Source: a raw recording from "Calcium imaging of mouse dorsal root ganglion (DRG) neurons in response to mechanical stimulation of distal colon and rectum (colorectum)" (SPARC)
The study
The authors removed mouse colorectum with spinal nerves and T12 to S1 ganglia still attached, kept them in Krebs solution at 32–34°C, and recorded DRG neurons while stimulating the colorectum mechanically or chemically, to characterise colorectal afferents and map which ganglia hold them.

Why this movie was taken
It is one of many recordings made across ganglia, animals and stimuli, not chosen for its content. It shows a live T12 ganglion from mouse 20200828 (zymosan group; sex and age not given). VGLUT2 sensory neurons express GCaMP6f, brighter when calcium rises; only a small share of a ganglion's neurons serve the colon. Judging by the file name, the stimulus is probably graded distension (15 to 60 mmHg); onset times are not recorded. Left: widefield fluorescence, reduced in size. Right: the same field, aligned, showing local rise over baseline relative to surroundings (black none, white 6%), lightly smoothed. The right panel hides field-wide changes; focus shifts, movement or debris can light it up, and rings or crescents during shifts are probably dust. One frame in 7 of 1225 was kept (175), so brief events can be missed. No time stamps (complete recordings of this series last about 30–35 s); scale unknown.

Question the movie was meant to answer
Do any neurons in this ganglion change their calcium signal during the recording, and if so which, when and for how long?

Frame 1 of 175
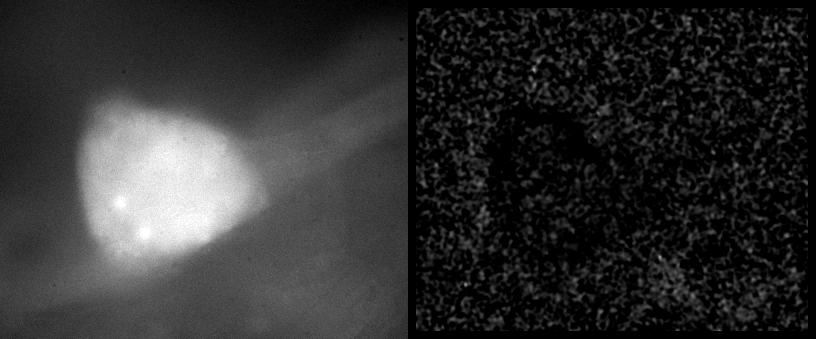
The T12 ganglion houses the cell bodies of sensory neurons, each sending one axon branch to the periphery and another to the spinal cord. It appears as a compact glowing body that tapers into a much dimmer nerve, because GCaMP6f fills the bulky somata of VGLUT2 neurons, while thin axons contribute little light. In colorectal afferents generally, stretch of the gut wall opens mechanically gated channels in the endings, and spikes travel past the ganglion toward the cord. Spikes that invade the soma open voltage-gated calcium channels, so GCaMP6f brightens within a fraction of a second and fades more slowly as calcium is cleared. Distension, if that is the stimulus, asks which few of these somata receive colonic input, in a mouse whose zymosan treatment may have sensitised its afferents.

For now the ganglion looks quiet: the change map holds only fine-grained noise, with no soma-sized rise inside it. Two small spots, probably somata, already outshine their neighbours near the margin away from the tapered end. Since they show no rise over baseline, they may hold high resting calcium, express more sensor or be unhealthy; brightness alone does not make them active. Most other somata blur together in widefield light.

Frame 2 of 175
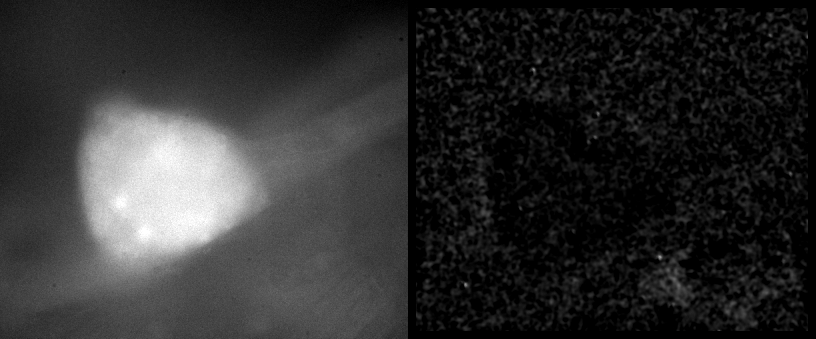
The ganglion stays quiet: none of its neurons shows a calcium rise that stands out from the noise. The two bright somata keep their glow without gaining over baseline, which fits a steady resting signal better than a burst of firing, though weak activity could be lost under the light from out-of-focus neighbours.

The few specks in the change map are much smaller than a soma, so they are probably dust, and the faint diffuse patch lies in tissue outside the ganglion, where no cell bodies are evident. The preparation is not moving yet, so neither comes from a fresh shift, and neither reports spiking. A silent T12 ganglion at this point could mean that distension has not begun, that pressure is still below the afferents' threshold, or that few of the neurons in view serve the colorectum. The frames cannot yet separate these.

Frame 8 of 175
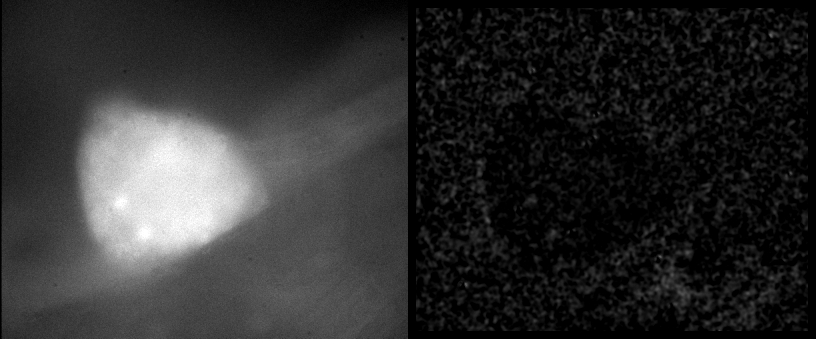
The ganglion is probably being pulled for the first time, and no neuron convincingly answers. From frame 7 the tissue begins to slide, and dust on the optics shifts against it. Distension could do this by tugging on the attached nerve, although bath flow could too, so it is only a possible stimulus onset.

Just before the slide, a faint patch of about soma size or a little larger glows near the upper margin, toward the tapered end, for about half a second (frames 4-6), then goes. One weakly firing VGLUT2 neuron could do this, since GCaMP6f signals a brief spike burst as a small, short rise. However, the patch sits beside dust specks and vanishes exactly as the tissue moves, so a position-linked change in brightness explains it better. I count it as a weak candidate only.

The two bright somata show a barely detectable rise together. Neurons with separate inputs seldom start together, so movement or focus is more likely than shared spiking.

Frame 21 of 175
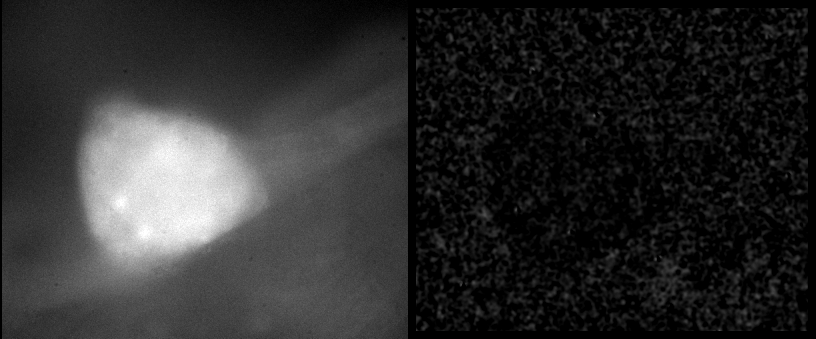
The ganglion is now held out of place, and its neurons stay silent. By frame 10 the tissue has moved by about a sixth of a soma's width, and it stays there for the rest of this stretch, more than two seconds. A sustained shift fits a maintained pull, such as the gut held distended at a low pressure, better than a passing jolt, though steady bath flow remains possible.

If pressure is being held, no visible T12 neuron reports it: no soma shows a rise that lasts or stands clear of the noise. The weak candidate near the upper margin does not clearly light up again, and the two bright somata show only a slight flicker, as small movement or focus change would produce. A spike burst would give a quick rise and a smoother decay in GCaMP6f.

The diffuse patch outside the ganglion fades slowly, probably through bleaching, without involving cell bodies.

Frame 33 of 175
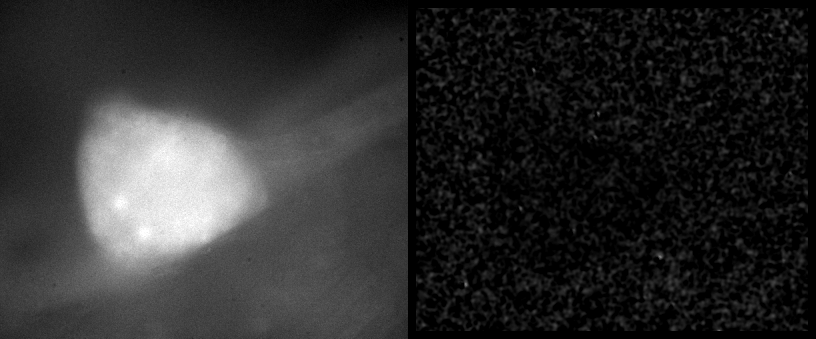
The pull on the ganglion is released, with no visible neuron having answered it. The tissue stays displaced until about frame 30, then slides back to its starting position by frame 34, so the shift lasted about 25 kept frames, or roughly five seconds if the recording lasts about 35 s. An earlier study with a similar colorectum-ganglion preparation used distension steps of exactly five seconds (PMC6513768), so this was probably the lowest pressure step.

No soma shows a rise that builds and then decays as GCaMP6f would after a spike burst, either during the hold or as it ends. The two bright somata hold their glow. Specks sharpen together as the tissue returns, both inside and outside the ganglion, and a faint strip along the margin farthest from the taper follows the tissue edge rather than a cell body, so movement explains both.

Low pressure may lie below these neurons' thresholds, or few of them may reach the gut. Weak or brief firing could still be missed, since out-of-focus light dilutes each soma's signal.

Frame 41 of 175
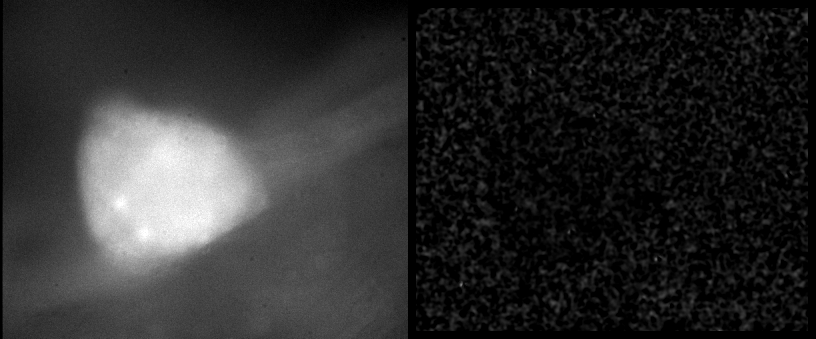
The ganglion rests for about one second and is then pulled a second time, still without a visible neuronal response. The tissue sits at its original position from frame 34 to 38, then moves again from frame 39 in the same direction as before, reaching slightly beyond its earlier displacement by the end. A repeat in one direction, after a short pause, fits a stepped stimulus such as the next distension pressure better than random drift; pulsing bath flow could mimic it.

No soma gains calcium signal above the noise at this onset, although rapidly adapting afferents would be expected to fire most then. The two bright somata hold their steady glow. Near the weak candidate at the upper margin, a tiny ring forms beside the specks while the tissue is at rest, then fades as it moves. It is smaller than a soma and hollow, whereas GCaMP6f should fill a firing cell body, so it is most likely dust.

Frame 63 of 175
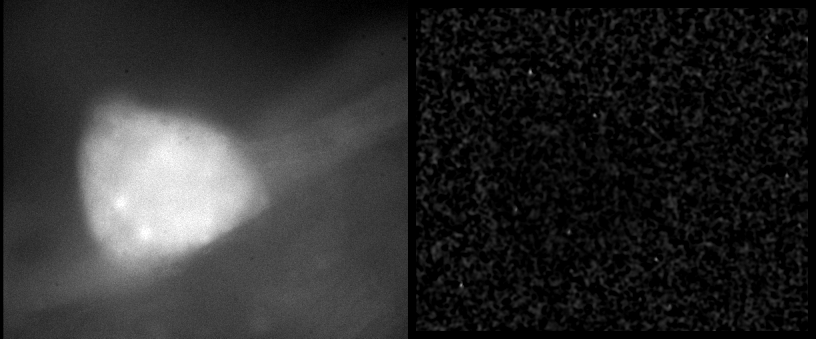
The ganglion is held displaced through this whole stretch, by about a quarter of a soma's width and farther than the first time, yet its neurons stay at rest. No soma shows a rise that lasts or spreads across a cell body, and the two bright somata hold their glow. The specks that sharpen and fade, several of them well outside the ganglion, report small shifts of the preparation rather than calcium entry.

A larger pull suggests a higher pressure, if distension causes it. Silence would then mean either that this pressure is below threshold for the neurons in view or that few of them reach the gut. Thoracolumbar ganglia T10 to L1 do house splanchnic colorectal afferents (PMC6288476), but lumbosacral ganglia house more (PMC12401814), and muscular stretch afferents are rare in the splanchnic pathway (PMC6288476), so few responders would be unsurprising in T12.

No strong spontaneous firing is visible either, although zymosan can make colorectal afferents more excitable in other work. Spikes arriving singly could go unseen.

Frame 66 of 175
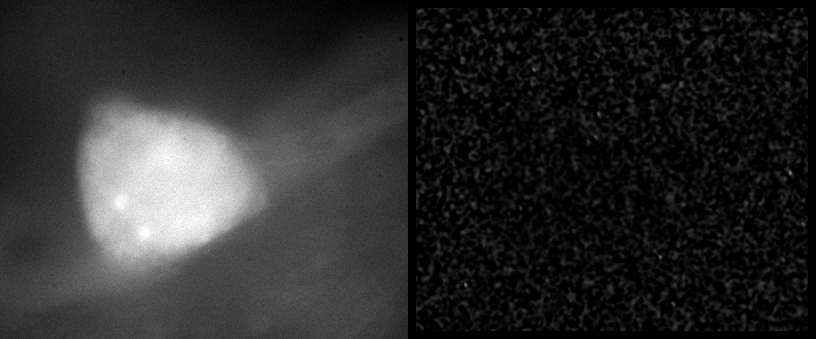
The second pull on the ganglion ends here, and its neurons stay at rest. Within about three kept frames the tissue slides back to the same starting position as before. The displacement lasted about 25 kept frames, as the first one did, so something is pulling for a fixed time. A timed distension step would do this; irregular gut contractions fit less well.

No soma gains calcium signal above the noise, and the two bright somata keep the same glow. GCaMP6f decays over several hundred milliseconds or more after a strong burst, so firing late in the hold should still be visible here; single spikes might not be. The specks, including those beside the upper margin, fade and partly return during the slide, which again ties them to movement.

If this was a second pressure step, no visible T12 neuron reported its hold or its release with a detectable calcium rise.

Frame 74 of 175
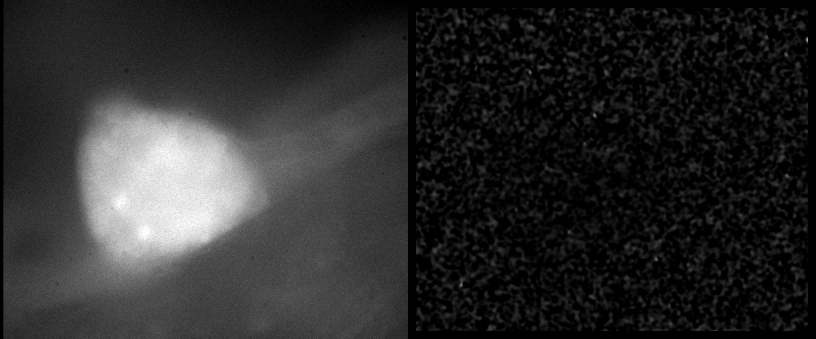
The ganglion is pulled a third time, after a rest of about one and a half seconds, and its neurons remain silent. The tissue sits still from frame 66 to 71, then moves from frame 72, again about 33 kept frames after the previous start. By frame 74 it has already gone as far as in the second pull. This regular timing argues against drift and for a controlled stimulus, probably the next distension step, though pulsing flow is not excluded.

No soma develops a rise that fills a cell body and then decays, either in the pause or at this onset, and the two bright somata hold their steady glow. As the tissue moves, the specks in the change map nearly vanish and reappear displaced together by a small step. A firing neuron would keep its place in the aligned tissue, so these specks are very unlikely to be calcium signals.

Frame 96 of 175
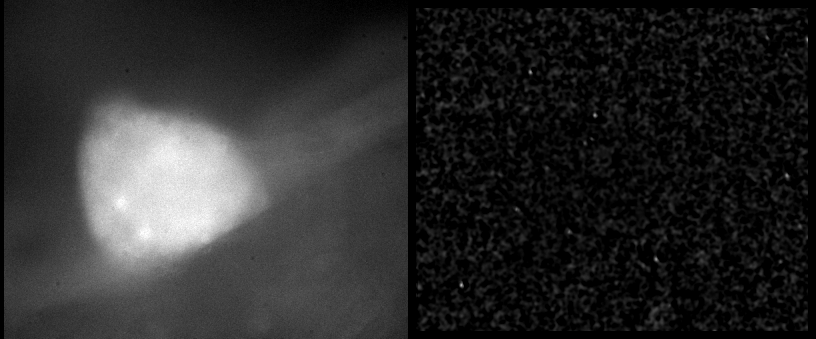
The ganglion is held displaced for this whole stretch, a little over four seconds and farther than in either earlier pull, and its neurons still do not respond. No soma brightens and then decays, and the two bright somata hold their glow. The ganglion as a whole shows no brightening either, which argues against a large shared calcium rise that the change map would hide.

Many stretch-sensitive colorectal afferents fire while pressure is held, and their calcium should then stay raised for seconds. Splanchnic muscular afferents adapt faster than pelvic ones, and mesenteric afferents often adapt rapidly and have high thresholds (PMC6288476), so T12 input might be brief or need more pressure. A short response at the onset could fall between the kept frames or be too weak to see.

The specks keep far smaller than a soma, inside and outside the ganglion alike, so dust against displaced tissue still explains them best.

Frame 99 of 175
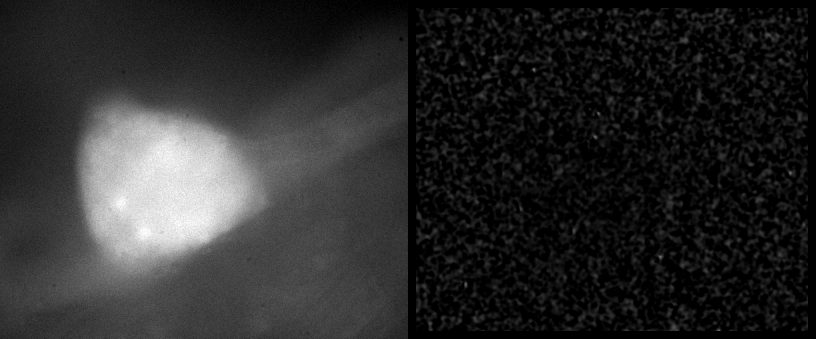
The third pull ends, and the ganglion's neurons stay at rest over this roughly half-second: no soma gains calcium signal above the noise, and the two bright somata keep their glow.

The tissue slides back to the same resting position, again about five seconds after this pull began. The specks in the change map fade almost together, then partly return slightly displaced, including those beside the upper margin. Calcium leaving several firing neurons would decay smoothly in place, not vanish and reappear beside the old spot.

This is the third such return, after those near frames 33 and 65, so the returns are about as evenly spaced as the starts. That regularity favours timed distension steps pulling through the nerve over irregular bath flow or gut contraction. If so, three steps have now passed, and no visible T12 neuron has reported one with a detectable calcium rise.

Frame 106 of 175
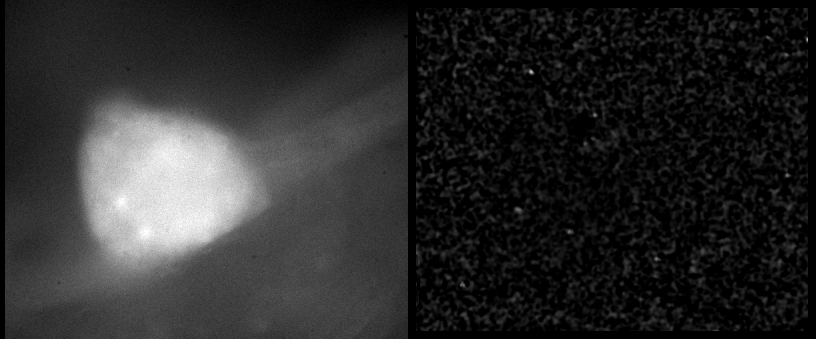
The ganglion is pulled a fourth time, abruptly, and its neurons do not answer at once. After resting from frame 100 to about 104, the tissue jumps between frames 105 and 106 by more than a third of a soma's width, the largest shift so far and partly in a new direction. It comes on the same schedule as the others, so it is probably the highest distension step, which should be well into the noxious range.

No soma fills with a calcium rise, and the two bright somata hold their glow. Specks are weak until the jump, then several brighten together. One inside the ganglion lies close to a bright soma and could be mistaken for that neuron starting to fire. However, it sits beside the cell body rather than over it, and specks well outside the ganglion brighten in the same frame, so displaced dust is far likelier. A spike burst would leave a rise that lingers in place, which later frames can test.

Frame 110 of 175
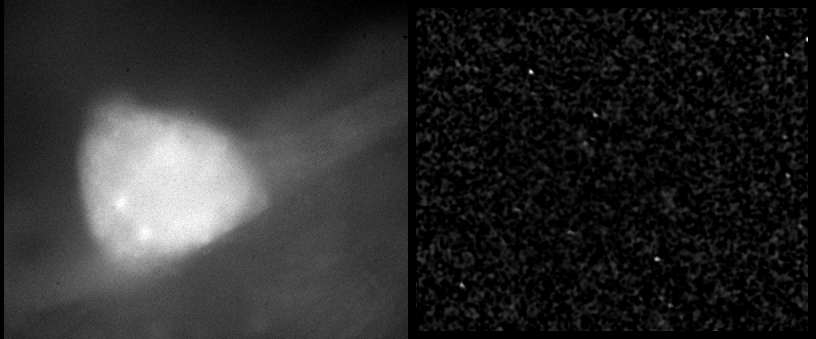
The ganglion is held at its largest displacement, and its neurons still show no clear response after most of a second. The speck beside the bright soma weakens over the next few kept frames while that soma keeps its steady glow. Calcium entering during a spike burst would have filled the cell body and faded smoothly in place. Other specks, including ones well outside the ganglion, sharpen meanwhile, so displaced dust remains the best reading.

A faint patch, perhaps soma-sized, appears at the tapered tip, where the cell bodies give way to nerve, in the last two frames. A weakly active neuron there could produce it, but it barely clears the noise and lies at a steep brightness edge that the displacement would disturb. It deserves a check in later frames, not a claim of activity: a driven afferent should grow brighter or persist at that spot.

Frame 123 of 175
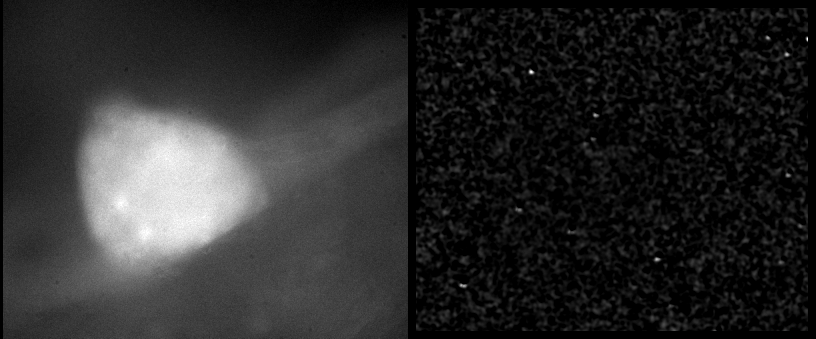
One neuron near the upper margin probably fires briefly while the ganglion is held at its largest displacement. A soma-sized patch brightens there for about three kept frames around frame 119, a little over half a second, and fades in place. It is the clearest rise inside the ganglion at that moment and stands apart from the dust specks beside it, which keep still, so a short spike burst is likelier than movement. A fainter rise at the same spot around frames 111 to 114 barely clears the noise. The site lies about one soma's width from the faint patch seen before the first pull, so the two should not be treated as one cell.

If this displacement is the highest pressure step, the neuron could be a high-threshold afferent with intermittent firing, but spontaneous bursts are possible. No neuron shows sustained firing, and the faint patch at the tapered tip does not persist.

Near the end the tissue eases slightly sideways, lengthening several specks in the same direction.

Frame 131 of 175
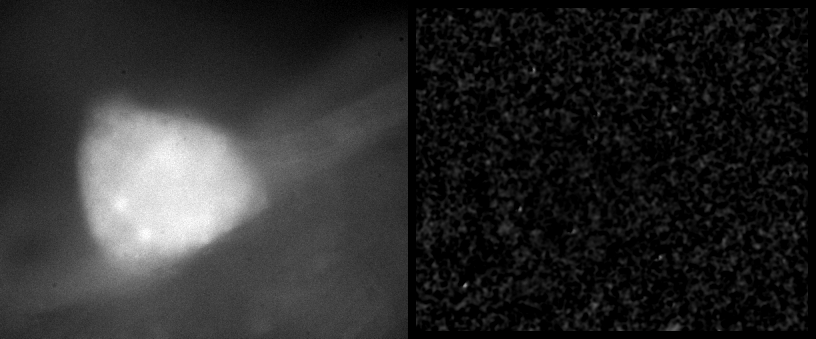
The largest pull on the ganglion ends, with no further response from its neurons during this last second and a half. The tissue stays displaced until about frame 129, then returns by frame 131 to nearly the same resting position as after the other three pulls. It was held for about 25 kept frames, as before. Four pulls of equal length and increasing size match a four-step distension protocol, 15 to 60 mmHg for five seconds each, used in similar recordings (PMC6513768), so pressure has probably just been released.

No soma shows a clear calcium rise, the neuron near the upper margin is quiet, and the two bright somata keep their glow. In the last two kept frames a very faint, soft patch appears at the ganglion margin beside the bright somata. A weakly firing neuron could produce it, but it barely exceeds the noise, arrives with the slide and lies at a steep tissue edge. Movement is likelier; a driven afferent should strengthen or linger there.

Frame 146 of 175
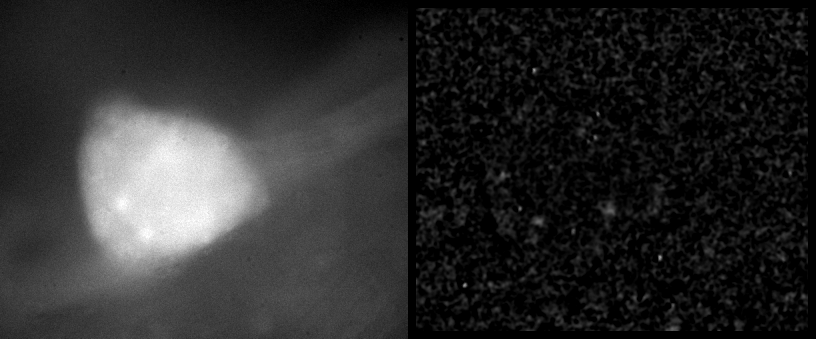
Neurons in the ganglion now respond one after another, while the tissue lies still at its resting position. The upper neuron lights up first, from frame 138, at the site that flickered near frame 119. It peaks at 139 about 2% over its surroundings and fades in place within about a second, as after a short spike burst. A deeper neuron toward the tapered end starts at about the same time, peaks near 142 and stays raised through 146, so it probably keeps firing. A third, between the two bright somata, starts to rise at about 142 and is clear from 144. A weaker patch at the margin farthest from the taper appears only at 145-146, beside a dust speck, and is unproven.

Dust holds its place throughout, so movement does not explain these rises.

The first begin about 1.4 s after the last pull ended. If the pulls were pressure steps, these are not responses to rising stretch. Delayed afterdischarge, the emptied gut contracting, or spontaneous firing could each explain them.

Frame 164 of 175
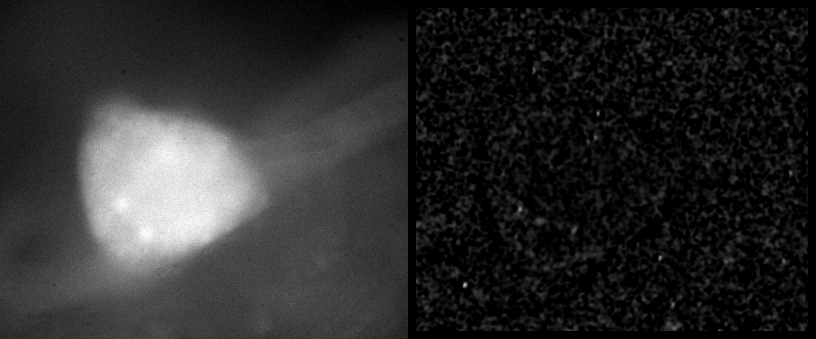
Two of the responding neurons recover while a third keeps its calcium raised. The deeper neuron, toward the tapered end, dims from about frame 147, is at less than half its peak by 150 and reaches the noise by about 155. Such a fade suggests that its firing stopped or fell sharply, leaving pumps and exchangers to clear the calcium. The upper neuron shows a last faint trace around 147 and is then silent. The weak far-margin patch fades too and remains unproven.

The neuron between the two bright somata behaves differently: it stays about 1.5% above its surroundings through frame 161, then eases to about two-thirds of its peak by 164 without returning to rest. At roughly five kept frames per second, that is more than four seconds so far, far longer than GCaMP6f should take to decay after one burst, so it probably fires continuously or clears calcium slowly.

The tissue stays still throughout, so movement does not explain the decays or the plateau. If the pulls were distensions, this firing outlasts the last one.

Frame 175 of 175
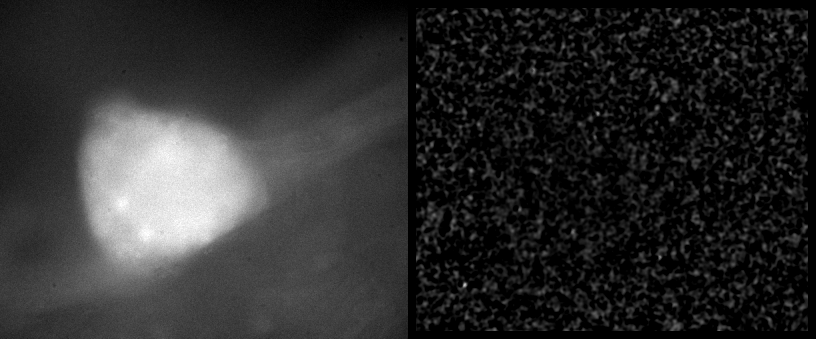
One neuron is still active as the recording ends, while the rest of the ganglion is close to rest. The neuron between the two bright somata keeps its calcium raised to the last frames, at roughly two-thirds of its peak or more, with small fluctuations but no return to baseline. It is the clearest rise anywhere in the ganglion here. It has now lasted over six seconds, so continued firing is likelier than the tail of one burst, though slow calcium clearance could contribute. The coarser noise in the last frame hides it in the change map only partly.

The upper and deeper neurons stay silent, and the two bright somata keep their glow. The tissue does not move.

Overall, three neurons probably changed: the upper one briefly and more than once, the deeper one for about two seconds, and this one persistently. Nearly all of that activity followed the last of four regular displacements. Sparse, delayed activity fits limited or indirect colorectal input to T12, but spontaneous firing fits too.

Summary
This T12 ganglion holds the cell bodies of sensory neurons. If spikes from peripheral endings invade a soma, voltage-gated calcium channels open and GCaMP6f brightens; pumps and exchangers then restore calcium. The ganglion was displaced four times on a regular schedule, at about frames 7-32, 39-65, 72-98 and 105-131, each time farther and each time returning to nearly the same position. These are probably distension steps tugging on the nerve: similar recordings used four five-second steps, 15 to 60 mmHg (PMC6513768), and that timing gives about five kept frames per second. No neuron showed a sustained calcium rise during any displacement. One near the upper margin probably fired briefly around frame 119, in the largest. About 1.4 s after the last release, with the tissue still, that neuron rose again at frames 138-142. A deeper neuron toward the tapered end rose at about the same time, peaked at 142-146 and was back near rest by about 155. A third, between two persistently bright somata, rose from about 142 and was still raised at frame 175.

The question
Yes, a few neurons changed, all weakly (about 2% at most) and nearly all late. The third neuron, between the bright somata, changed for longest: from about frame 142 to the end, over six seconds. The deeper neuron was raised for about two seconds, mainly 140-148. The upper neuron rose for under a second at 138-142, and probably around 119. The far-margin patch at 145-146 is unproven, and the early flicker at frames 4-6 lies at a different spot and vanished as the tissue moved. Frames 1, 33, 63 and 96 show no convincing somatic response; frame 175 still holds the third neuron's rise. Onsets were not recorded and the link to distension is inferred from movement, so none of these cells can be called a colorectal afferent. Widefield blur and skipped frames may hide weak or brief responses.

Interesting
First, most activity followed the last displacement instead of accompanying it. A second recording of this ganglion (Lyr2) shows the same displacement schedule and one brief soma-sized rise soon after the fourth release. Afterdischarge, contraction of the emptied gut or spontaneous firing could explain this; confidence in the timing is fairly high, in the cause low. Repeated trials with colonic pressure recorded, with and without smooth muscle block, and unstimulated recordings of equal length would separate these.

Second, three neurons gave three time courses: brief and repeated, about two seconds, and persistent. They might differ in firing pattern or calcium clearance; confidence is moderate for the difference and low for its cause, with one event in most cells. Full-rate traces and single-unit recording from the same somata would test this.

Third, the displacement grew with each step, roughly doubling from first to fourth. If distension pulls the ganglion through its nerve, traction itself might excite or damage axons. The movement is certain, its source probable. Distending with the nerve slackened, or pulling the nerve without distension, would show which.

